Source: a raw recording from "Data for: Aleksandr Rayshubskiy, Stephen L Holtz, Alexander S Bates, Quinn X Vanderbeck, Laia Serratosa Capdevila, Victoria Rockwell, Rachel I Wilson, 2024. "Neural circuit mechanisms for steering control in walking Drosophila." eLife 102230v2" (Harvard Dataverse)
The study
The paper concerns steering control in walking Drosophila. This deposit holds 177 volumetric two-photon trials of the central complex, from four experimental and four control flies. Names suggest pump puffs (presumably ATP) meant to activate P-EN1 neurons through the ATP-gated channel P2X2, while E-PG compass neurons are imaged.

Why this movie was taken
It is one trial of many, control fly 01, trial 2, inferred to carry P2X2 without a P-EN1 driver, so it shows what happens around puffs without that targeting. The living fly is inferred to be tethered on a ball; walking is not shown. Top: green, inferred GCaMP6f in E-PG neurons; magenta, red detector, source unknown. Bottom: green dF/F of the same field, black-red-yellow-white for 0 to 2.7, F being each pixel's 20th percentile. The neuropil is not named (possibly ellipsoid body); scale and orientation are unknown. 250 frames, 0.2421 s each, 0 to 60.5 s; each averages 3 volumes of 16 planes, so depths overlap. Smoothed, no motion correction: brain movement can change dF/F. Inferred puffs at 6.9, 15.9, 22.6, 28.5, 34.9, 40.5, 46.6, 57.0 s.

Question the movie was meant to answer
Does the green signal change in strength or position over the trial, and does any change relate to the puff times?

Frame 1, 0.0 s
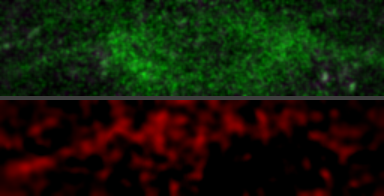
E-PG neurons form the fly's heading compass. In other work, each E-PG has dendrites in one wedge of the ellipsoid body, and together they hold a single bump of activity whose position tracks heading, sustained by local excitation and broad inhibition. E-PGs excite P-EN1 neurons in the protocerebral bridge. P-EN1s also receive turning signals and project back to the ellipsoid body with an offset, pushing the bump around as the fly turns. Puffing ATP onto P-EN1s that express P2X2 should therefore displace the compass. This control fly probably lacks the channel in those cells, so any change around its puffs should reflect spontaneous activity, the fly's own turning, or effects of the puff itself, such as brain movement.

Before the first puff, the E-PG population appears to be in a low-calcium state. GCaMP fills two broad, brighter regions of neuropil around a dimmer middle, but that brightness also depends on neurite density and indicator expression. Relative to each pixel's own baseline, calcium is only weakly and patchily raised, and much of one bright region sits near its floor. No compact, strong bump stands out, though overlapping depths could blur one, and patches this weak could largely be noise.

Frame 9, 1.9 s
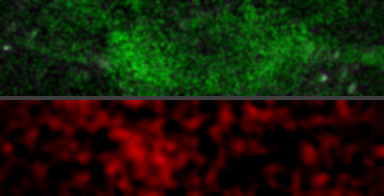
The E-PG population now shows a weak one-sided bias in calcium, well before the first puff. In the bright region opposite the one sitting near its floor, GCaMP rises above baseline by 0.2 s, is strongest and most compact around 0.7 s, then weakens and breaks up by 1.5 s before partly recovering at 1.9 s. At 0.5 to 0.7 s the patch also reaches toward the lower neuropil. The opposite region stays mostly low throughout.

If this is neural, a subset of E-PGs is probably firing a little more than the rest, as a weak heading bump held by local excitation and broad inhibition would require. The fall within a few hundred milliseconds is plausible for GCaMP6f, but the changes are close to the frame-to-frame flicker, so the bias is weak and intermittent rather than steady. Sideways brain movement alone is a poor explanation, because the tissue is in nearly the same place when the patch is strongest and when it has faded; a change in depth could still contribute. No puff can explain it: it is this fly's spontaneous background.

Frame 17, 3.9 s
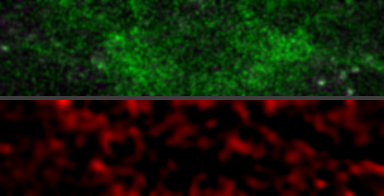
The weak one-sided E-PG bias does not last, and for about a second the whole population looks quiet. GCaMP in that region falls toward baseline within about 0.3 s of 1.9 s, and by 2.7 to 3.2 s both it and the lower neuropil bridging the two bright regions sit near their floors. A lapse in weak E-PG firing could let calcium fall that fast, but tissue leaving the sampled depth could look the same.

At 3.4 s a small patch appears in the bridge on the clustered-spot side and fades by 3.9 s. The small spots had already been displaced during the quiet period and have not moved further when it appears, so sideways movement is a poor explanation for it; it may be a brief flicker of E-PG activity, though it is barely above the noise. The brain then jerks the other way, most strongly at 3.9 s, perhaps as the fly walked or strained. A streak along one region's edge and a fine lateral process at 3.2 s does suit a small displacement. Because baselines are fixed in place, such shifts can mimic weak calcium changes, and all of this precedes the first puff.

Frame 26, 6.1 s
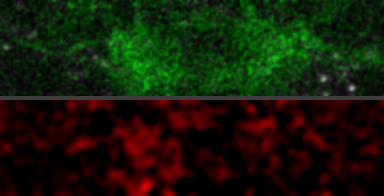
A subset of E-PG neurons may briefly become more active before the first puff. Calcium rises together across the bright region farther from the brightest cluster of small spots, appearing at 4.6 s, becoming most coherent at 4.9 s, and breaking up by 5.3 to 5.8 s. A weaker patch returns there at 6.1 s. Because the opposite region does not rise with it at 4.6 to 4.9 s, a weak compass bump that forms and lapses is possible. It does not visibly travel around the neuropil.

Brain movement remains a strong alternative. The spots have already shifted by 4.4 s, stay displaced during the rise, move partly back as it fades, and shift slightly again at 6.1 s. A streak along the opposite lateral process at 4.9 s also fits displacement. Yet at 4.4 s the tissue had moved without this broad rise, so in-plane shift alone may not explain it; depth changes could. Either way, such fluctuations belong to the pre-puff background.

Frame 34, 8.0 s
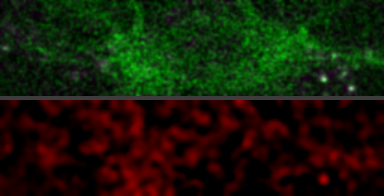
A subset of E-PG neurons in the bright region farther from the clustered spots probably holds a weak compass bump through the first puff. Calcium there is already raised at 6.1 to 6.8 s, so the inferred puff at 6.9 s cannot have started it. The patch broadens at 7.0 s, peaks modestly at 7.3 s and by 8.0 s is scattered, back near its pre-puff level. The opposite region stays mostly low, and the bump does not jump or travel there, as expected if P-EN1s lack the channel.

The modest peak is hard to credit to the puff. The small spots dim and shift at 7.0 to 7.3 s, and a streak appears along the opposite lateral process, so the brain probably moved in depth as well as sideways, whether from the puff or the fly. Shifts at least as large occur before any puff, at 3.9 and 5.6 s. The patch was present before this movement and remains, weakly, once the spots have returned. That, and its recurrence on one side, modestly favours real E-PG activity over sideways motion alone.

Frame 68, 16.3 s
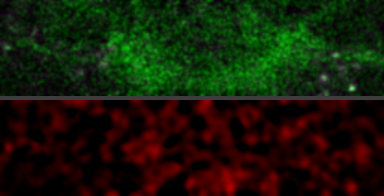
A subset of E-PG neurons in the lower bridge of neuropil between the two bright regions becomes strongly active from about 8.7 to 10.2 s, the first convincing compass bump in this trial. GCaMP starts to rise at 8.5 s and holds a plateau in one compact patch, reaching from mid-bridge toward the clustered spots, while the raw signal also brightens. The brain jerks as the bump forms, most at 9.0 s, but the patch outlasts the jerk: the spots are back near their place by 9.7 s and it is still bright. An even larger jerk near 14.3 s brings no such bump, so sideways motion is not its cause.

The bump forms 1.6 to 1.8 s after the puff, late for fast P2X2 gating, so it is probably spontaneous or tied to a turn; the jerk at its onset would fit the fly moving. By 10.4 s only weak patches remain, and the bridge sits near its floor for most of 12.1 to 13.6 s while the region farther from the spots rises modestly and intermittently.

At 16.3 s, 0.4 s after the second puff, the bridge is weakly raised. This is far smaller than the earlier bump, and too slight to credit to the puff.

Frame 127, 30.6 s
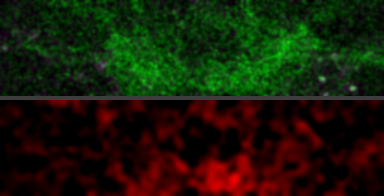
The E-PG compass now behaves like a single bump travelling between two places, as a ring held by broad inhibition should. A weak bump in the bright region farther from the clustered spots comes and goes from 16.8 to 20.4 s. It then passes through mid-bridge and within about 0.7 s becomes a strong, compact patch in the bridge nearer the spots, held from 20.6 to 22.8 s and drifting further toward them. From 23.1 to 23.6 s it goes back through mid-bridge and settles, weaker, in the opposite region until about 26.2 s. Neither place stands out at 26.5 to 27.2 s. The bridge then fires again from 27.6 s, is strongest at 28.4 to 29.2 s and is weak by 30.6 s. The opposite region is near its floor during each strong patch. The passage through neighbouring neuropil makes a moving bump likelier than two sites that merely take turns.

The brain hardly moves at the first burst's onset; it jerks at 27.9 s, during the second onset, but the burst outlasts that jerk.

The puffs do not explain this consistently. The first burst begins 4.7 s after the 15.9 s puff and 2 s before the next. The bump leaves the bridge within 1.0 s of the 22.6 s puff, but at 28.5 s, already near full strength, it stays put. Turning is a plausible driver, but the fly's walking is unseen.

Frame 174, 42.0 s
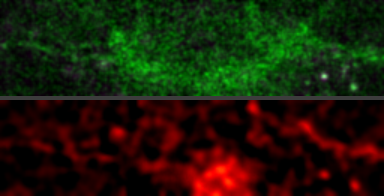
The E-PG bump crosses the neuropil, fades, and then a subset of neurons fires its strongest burst so far. As the bridge quiets after 30.6 s, a weak bump appears in the opposite region at 31.1 to 31.6 s and fades by 33 s. A faint, broad patch lies across the lower neuropil at 34.7 s, and the bridge on the clustered-spot side climbs from clearly raised at 35.0 s to strong by 35.2 s, staying near its peak to 36.2 s. Meanwhile the opposite region sits near its floor, as broad inhibition would produce. That side's upper tip and lateral process brighten too, probably neurites of the same active cells. The brain jerks at 35.2 s, but the spots are back in place by 35.7 s with the burst still at full strength, so motion does not explain it.

From 37.2 to 37.9 s the bump withdraws through mid-bridge to the opposite region, strongest there at 38.6 s. It returns to mid-bridge by 39.4 to 40.1 s and is spread weakly over both places at 41.1 s; the bridge is rising again at 41.8 to 42.0 s.

The burst begins almost exactly at the 34.9 s puff, so a puff-evoked sensory response or leaky P2X2 is possible. The 40.5 s puff, however, is followed by only weak, shifting patches, which spontaneous activity or turning could equally explain.

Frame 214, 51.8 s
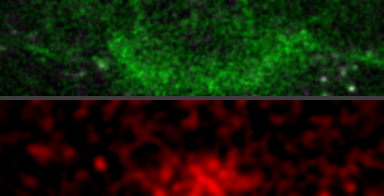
The E-PG compass builds another full-strength bump, matching or slightly exceeding the one near 36 s, then lets it go. In the bridge on the clustered-spot side, calcium climbs from 42.8 s, reaches the top of the dF/F scale by 43.5 to 43.7 s and is still high at 45.2 s. The same side's upper tip and lateral process brighten again, while the opposite region is near its floor. This repeats the 36.0 s pattern, supporting recurrent excitation within one E-PG subset and inhibition of the rest. The brain again jerks during the rise, at 43.2 s; the bump outlasts the jerk, so motion is not its main cause, though the jerk may mark a movement of the fly.

The bump has left the bridge by about 46.2 s, before the puff at 46.6 s, so that puff did not end it. The brain jerks hardest at 47.4 s, 0.8 s after the puff, without any strong bump. A weak bump then wanders: mid-bridge at 48.8 to 49.1 s, the opposite region at 49.3 to 50.3 s, and mid-bridge again from 50.5 to 51.8 s. The strong burst began about 2.3 s after the 40.5 s puff, and no strong bump follows the 46.6 s puff in this interval, so spontaneous activity or turning remains likelier than a puff response.

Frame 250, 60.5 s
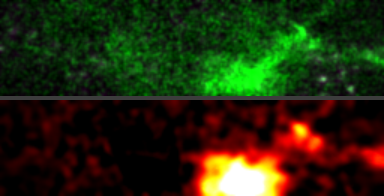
The E-PG bump moves out and back across the same neuropil and ends in an especially strong, broad burst. From a weak mid-bridge patch at 51.8 s, calcium rises in the bridge on the clustered-spot side from 52.0 s, peaks at 52.7 to 53.0 s and stays high to 54.7 s. The bump then slides through mid-bridge from 54.7 to 55.2 s and settles, weaker, in the opposite region until about 57.1 s. A faint patch lies between the two at 58.3 to 59.0 s before the bridge fires again from 59.3 s, strong by 59.5 s and unfinished at 60.5 s, when the tip and lateral process brighten and the opposite region sits at its floor. This ordered passage suits one bump driven around the ring, as turning would produce. The brain jerks during both rises, at 52.5 s and more strongly at 59.5 s, but the bursts continue after the tissue has moved back or largely back, so motion is an unlikely main cause.

The 57.0 s puff does not visibly displace the bump: the opposite region is active before it and fades in place, still weakly active at 57.6 s. The final burst begins about 2.2 s later, and the earlier burst began 5.4 s after its puff, so such bursts need no immediate puff.

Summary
E-PG neurons hold a compass bump: in other work it moves around the ellipsoid body as the fly turns, with P-ENs providing the shift (PMC5440168). Here E-PG calcium was weak and patchy until about 8.5 s, with brain movement confounding some early changes. Seven bursts then formed in the lower bridge, at about 8.7–10.4, 20.6–23.2, 27.6–30.4, 35.0–37.5, 42.8–46.0 and 52.0–55.0 s, and from about 59.2 s, unfinished at 60.5 s. Peak calcium roughly tripled from the first burst to about 36 s, then stayed near the top of the dF/F scale. Several times, most clearly at 20.2–20.9, 23.1–23.8, 37.2–38.1 and 54.7–55.6 s, the bump passed through mid-bridge to or from the opposite bright region within about a second. That region held a weaker bump between bursts and sat near its floor during the strong ones. One bump moving between E-PG subsets fits this, with turning a probable but unseen driver. The brain jerked during six of the seven rises, but the bursts outlasted the jerks, survived correction for sideways shift, and did not accompany similar jerks elsewhere.

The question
E-PG calcium clearly changes in strength and position. No consistent puff relation appears. Burst onsets trail the latest puff by about 1.8, 4.7, 5.0, 0.1, 2.3, 5.4 and 2.2 s. Two bursts were already under way at the 22.6 and 28.5 s puffs, and the bridge bump had ended before the 46.6 s puff. Only the 34.9 s puff coincides with an onset. Neither bump changes nor brain jerks are larger after puffs than at arbitrary times. Two other control flies likewise show no puff-locked change, whereas in one fly inferred to carry P2X2 in P-EN1 neurons E-PG calcium rises within about 0.5 s of all five puffs. The movie therefore answers the first part clearly and the second partly: one control trial with eight inferred puff times and unseen walking cannot exclude weak or occasional effects.

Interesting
1. The same E-PG subset becomes active repeatedly, with later onsets 7–9 s apart, and the brain tends to jerk as it does so, more than chance timing predicts. The fly may be starting to walk or turn, carrying the bump back to a preferred heading. Recurrence and the coincidence are measured; their cause is not. A control trial with no logged puff also shows bumps crossing the neuropil. Ball tracking and randomised puffs would test this.

2. Bursts strengthen until about 36 s and then level off. The quiet bridge signal and the brightness of the small spots stay steady, which argues against gradual bleaching or focal drift. In other work E-PG bump amplitude varies with rotational velocity (PMC5440168), so faster turning is a plausible cause, or rising arousal. Walking speed and motion-corrected volumes would separate these.

3. The upper tip and lateral process brighten with the bridge on one side, about 0.2–0.5 s later. They may be neurites of one active subset, or the tip may lie at the far edge of a bump still moving. The opposite region's raw GCaMP falls about 7% below its quiet level during strong bursts, as inhibition of the other E-PGs would produce. Single-cell labelling, separated planes and blocking GABA and glutamate-gated chloride receptors would test it.

